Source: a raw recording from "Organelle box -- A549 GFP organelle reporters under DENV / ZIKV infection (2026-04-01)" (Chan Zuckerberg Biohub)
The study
Live A549 human lung adenocarcinoma cells, each well carrying one GFP-tagged organelle marker (SEC61B, TOMM20, EEA1 or CLTA), were imaged in 3D every 6 h on a spinning-disk confocal, uninfected or infected with Dengue or Zika virus, in two replicate wells each.

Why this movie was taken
It is one field of many in a systematic collection of organelle reporters under infection, not chosen for what it shows. Zika virus infection, well B6. Left: GFP-tagged TOMM20, a mitochondrial outer membrane marker, in grey. Right: label-free phase of the same field, one plane. No channel reports which cells are infected. Four frames, at 0, 6, 12 and 18 h after the first frame; filming began a few hours after virus was added, exact delay and dose not given. 0.352 µm per pixel, so each panel is about 210 µm wide. GFP is a maximum projection that may not span the cells' whole depth, shown with gamma 0.7 and fixed contrast; the brightest parts can saturate. No correction for bleaching, drift or focus was added. Cells can move, divide or detach unseen between frames. Uninfected fields (well B2) share the layout.

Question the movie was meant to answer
Do the distribution, shape or brightness of the TOMM20 signal, or the cells' appearance in phase, change over 18 h in a Zika-infected well, and how does this compare with uninfected fields?

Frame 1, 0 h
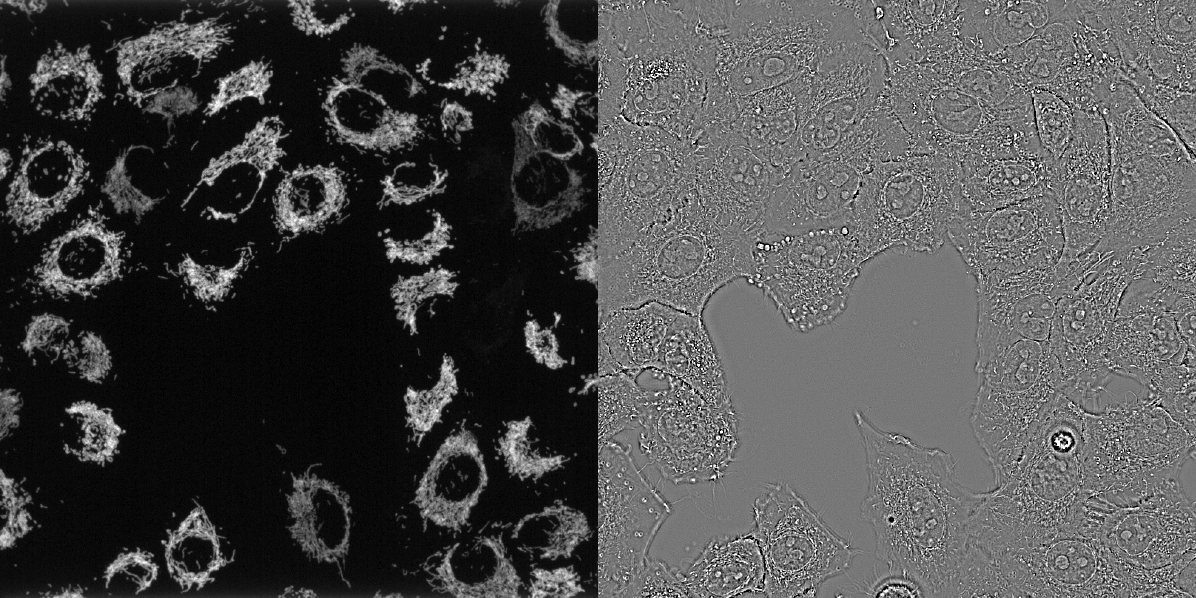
The system is a sheet of A549 lung epithelial cells whose mitochondria are outlined by GFP-tagged TOMM20, a receptor of the outer-membrane complex that imports nuclear-encoded proteins. Fusion and DRP1-driven fission normally balance mitochondrial length, while microtubule transport positions the organelles. Zika virus replicates on remodelled ER membranes that contact mitochondria, and the outer mitochondrial membrane also carries MAVS, which relays RNA sensing to the interferon response. In other studies, flaviviruses have either elongated or fragmented mitochondria depending on virus and cell type, so this movie asks whether either change, perinuclear collapse or cell damage develops.

At this early stage, most cells keep well-populated mitochondrial networks, packed as rings or one-sided crescents around unlabelled nuclei. They mix short rods with longer tubules, and isolated pieces lie toward the periphery. TOMM20 signal varies between neighbours, probably through unequal reporter expression. In phase, most cells are flat and spread, with distinct nuclei and nucleoli, bordering a cell-free gap. One cell at the gap carries small round vesicles or blebs along its margin, and a rounded body at the bottom edge could be a mitotic or detaching cell. Neither identifies infection, and since virus was added hours earlier, this is not a pre-infection baseline.

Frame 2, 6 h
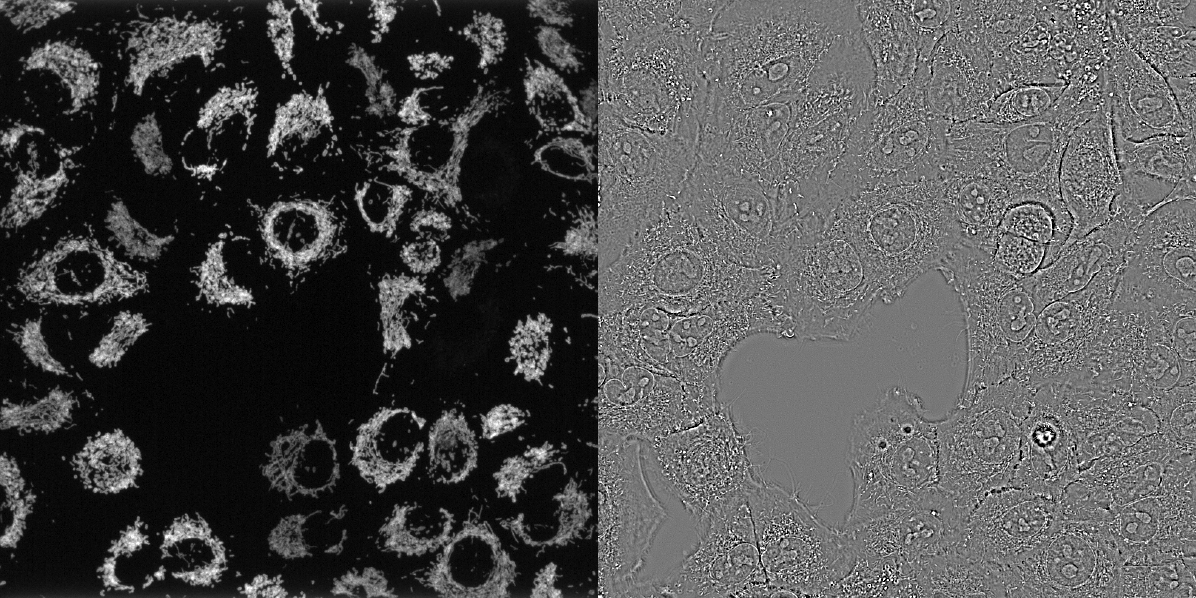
The epithelial sheet is still healthy enough to migrate and divide, with no clear virus-driven collapse of its mitochondria. Border cells have extended into the gap and narrowed it, most clearly along its lower side, as expected when A549 cells spread into open space. To the right of the gap, two small, closely apposed rounded cells have appeared, each with its own compact TOMM20 cluster. They are probably daughters of a recent division, although mitosis itself fell between frames.

Elsewhere, mitochondria still form rings and crescents of rods and tubules, and one clear ring beside the gap looks much as before. Some crescents look denser or are bordered by shorter pieces, but neighbouring cells keep long tubules. Fission, repositioning or changes in cell thickness could each explain this, so it is not evidence of infection. The earlier vesicle-lined margin has become smooth, suggesting that any blebbing was transient rather than progressive death.

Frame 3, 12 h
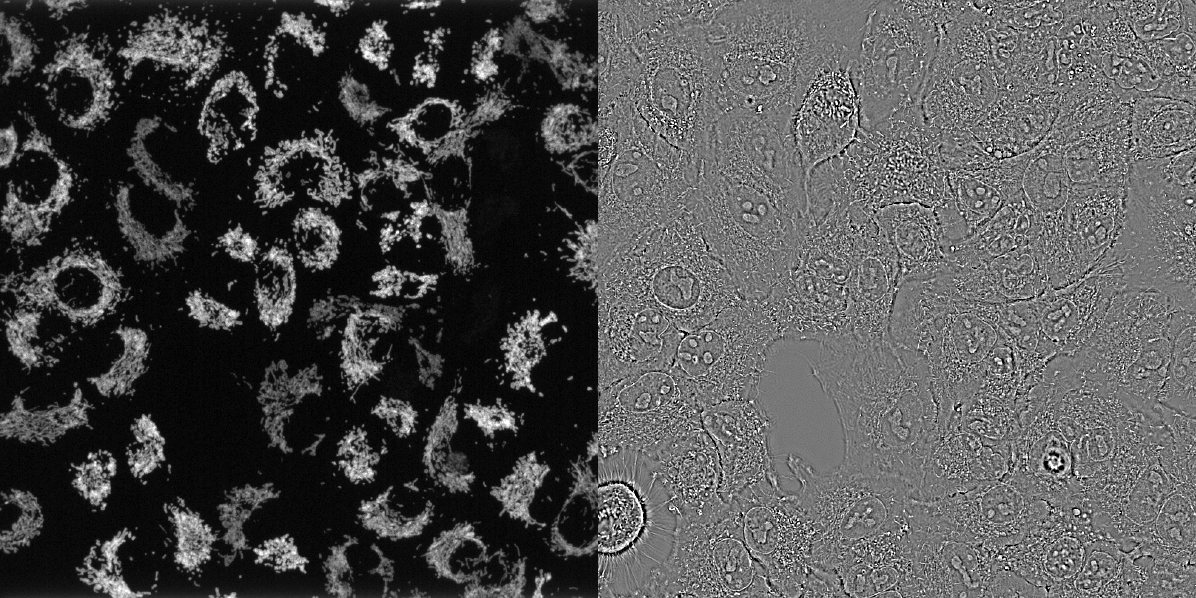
The A549 sheet keeps closing its gap, while some cells now have mitochondria that look more fragmented. Border cells have spread until only a small oval opening of about 940 µm² remains, roughly an eighth of its area at 0 h, so migration is still working.

Two neighbouring cells above the gap look coarse and granular in phase. The upper one has drawn in to a compact body with a thin tail. TOMM20 in both outlines short, thick or curled mitochondria around the nuclear region, and other cells to their right show rounded clumps. Dimmer neighbours keep finer networks, so the change is patchy. More DRP1-driven fission or swelling could explain it, prompted by infection, stress, contraction or entry into division. Across the field the loss of elongated texture is slight, and uninfected fields drift the same way as they fill, so it cannot be credited to Zika.

Where the clear ring lay beside the gap there are now two smaller rings, each around its own nucleus, and two compact clusters, as division of neighbouring cells would leave, though rearrangement could also do it. A newly rounded cell at the lower left edge is held by radiating retraction fibres, more typical of mitotic rounding than of death, though detachment remains possible.

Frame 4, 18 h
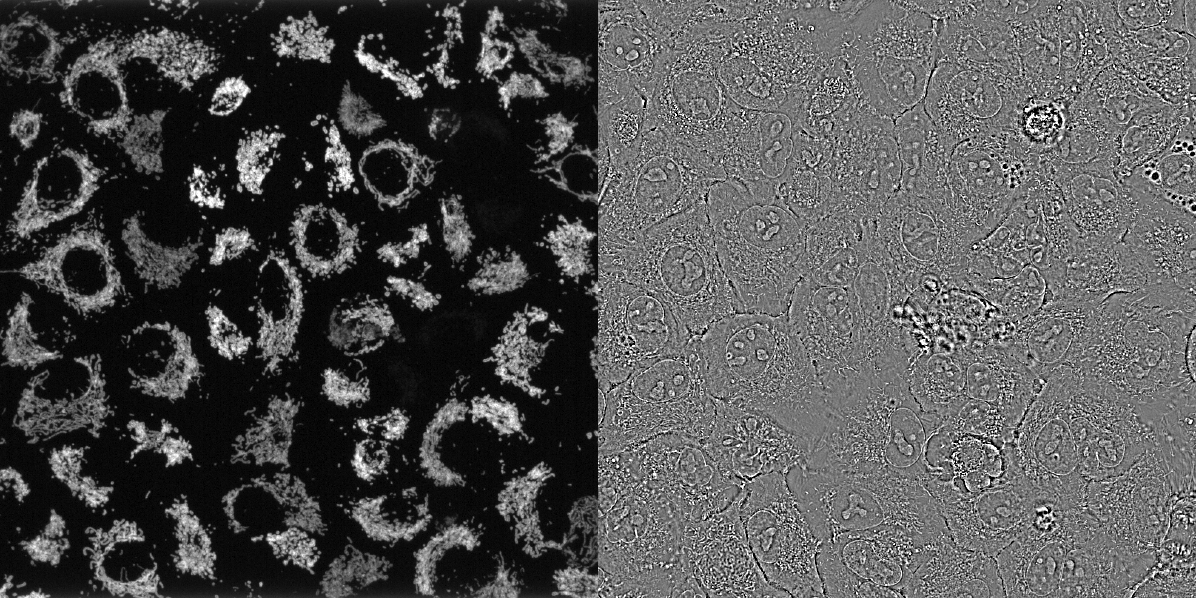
The A549 sheet has closed its gap, with flat cells now covering the former opening, while a few individual cells deteriorate. Up and right of that site, a cell has broken into coarse, bleb-like vesicles, and TOMM20 there shows a hazy patch beside tubules that may belong to an overlapping neighbour. This suggests cell death with mitochondrial breakdown. Two other cells have drawn into compact bodies with rough or ruffled rims, one in the upper right with very dim TOMM20, one below the dying cell; either could be dying or dividing. A cell at the right edge carries round vacuoles or blebs but keeps long tubules, so these need not accompany fragmentation.

Several upper cells now hold short, rounded mitochondria, some with hollow centres, as expected when a swollen or curled organelle is outlined by its outer membrane. Where the lower coarse granular cell lay, two narrow nuclei flank a new border with rounded mitochondria on their outer sides. This looks like a division, so the granular state need not have been damage. The rounded cell at the lower left has gone, by respreading, division or detachment.

TOMM20 shows no overall loss: its area grows as cells fill the field, at nearly constant brightness, as in uninfected fields. The vesiculated death is not matched in two uninfected fields at 18 h, but one of those has a blebbing rounded cell at 6 h, so Zika as cause remains a guess.

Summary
A549 cells spread and divide as an epithelial sheet while fusion, fission and transport reshape their mitochondria. TOMM20-GFP outlines these organelles. Zika could alter them through ER remodelling or innate signalling, but no marker shows which cells are infected.

At 0 h, the mitochondria formed rings and crescents of rods and tubules around the nuclei, beside an open gap of about 7,000 µm². By 6 h, border cells had roughly halved the gap, and a pair of small rounded cells suggested a recent division. At 12 h only about 940 µm² remained open. Some cells above it held short, thick or clumped mitochondria, two were coarse in phase, and a probable mitotic cell at the lower left was anchored by retraction fibres.

By 18 h the gap had closed and the sheet was crowded. One cell had broken into vesicles, others carried vacuoles or had rounded, and several upper cells held rounded mitochondria. One of the granular cells had probably divided. Most of the sheet stayed attached, and many cells kept tubular networks.

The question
Local changes occur, but none is clearly a Zika effect. TOMM20 stays perinuclear, as rings or crescents, throughout. Its area rises from 25% to 34% of the field as cells fill it, while brightness within that area rises only about 5%; two uninfected B2 fields rise from 21% to 33% and from 18% to 28%, with brightness up 3% and 1%. Mitochondria become shorter and rounder in some cells at 12 and 18 h. The field-wide loss of elongated texture is slight and occurs in the same direction in both uninfected fields, although the rounded, hollow mitochondria of the upper cells look more extreme than those inspected there; the measure is weak in densely packed cells. In phase, uninfected sheets also close their gaps, divide and carry droplets. Cells broken into vesicles at 18 h appear in this field and in two fields of the other Zika well, but not clearly in a second field of this well or in the two uninfected fields. One uninfected field does hold a blebbing rounded cell at 6 h. This hints at early virus-induced death but rests on a handful of cells. In other work, Zika-infected A549 layers began to round and lose electrical impedance about 24 h after infection (PMC9431523), so filming may end near the onset of damage.

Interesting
1. The rounded mitochondria of several upper cells may follow division: where one coarse granular cell lay at 12 h, two nuclei flank a new border at 18 h, with rounded mitochondria on their outer sides. Mitotic fission, swelling or infection could each contribute. High reporter expression is a weaker explanation, since local brightness does not reliably predict shape here and a very bright cell in another Zika field keeps long tubules. Confidence is low. Test with frequent imaging, a DNA dye and an infection stain.

2. Clear, round vacuoles or blebs appear in a cell at the right edge at 18 h, yet its mitochondria remain long tubules. Zika causes ER-derived vacuolation and paraptosis-like death in some other cells (PMC6971992), but uninfected fields also contain round droplets. The structures are clear, their cause is not. Test with SEC61B, viral envelope staining, caspase-3 and frequent imaging.

3. A small refractile body, about 8 µm across, persists over the lower-right cells through 12 h, and a probably corresponding body looks subdivided at 18 h, about 20 µm away. At 12 h a rounded patch of diffuse TOMM20-channel signal coincides with it, which favours a remnant of a reporter cell, perhaps engulfed by a neighbour, over inert debris; autofluorescence is possible. Confidence is low to moderate. Test with membrane and lysosome dyes in 3D.

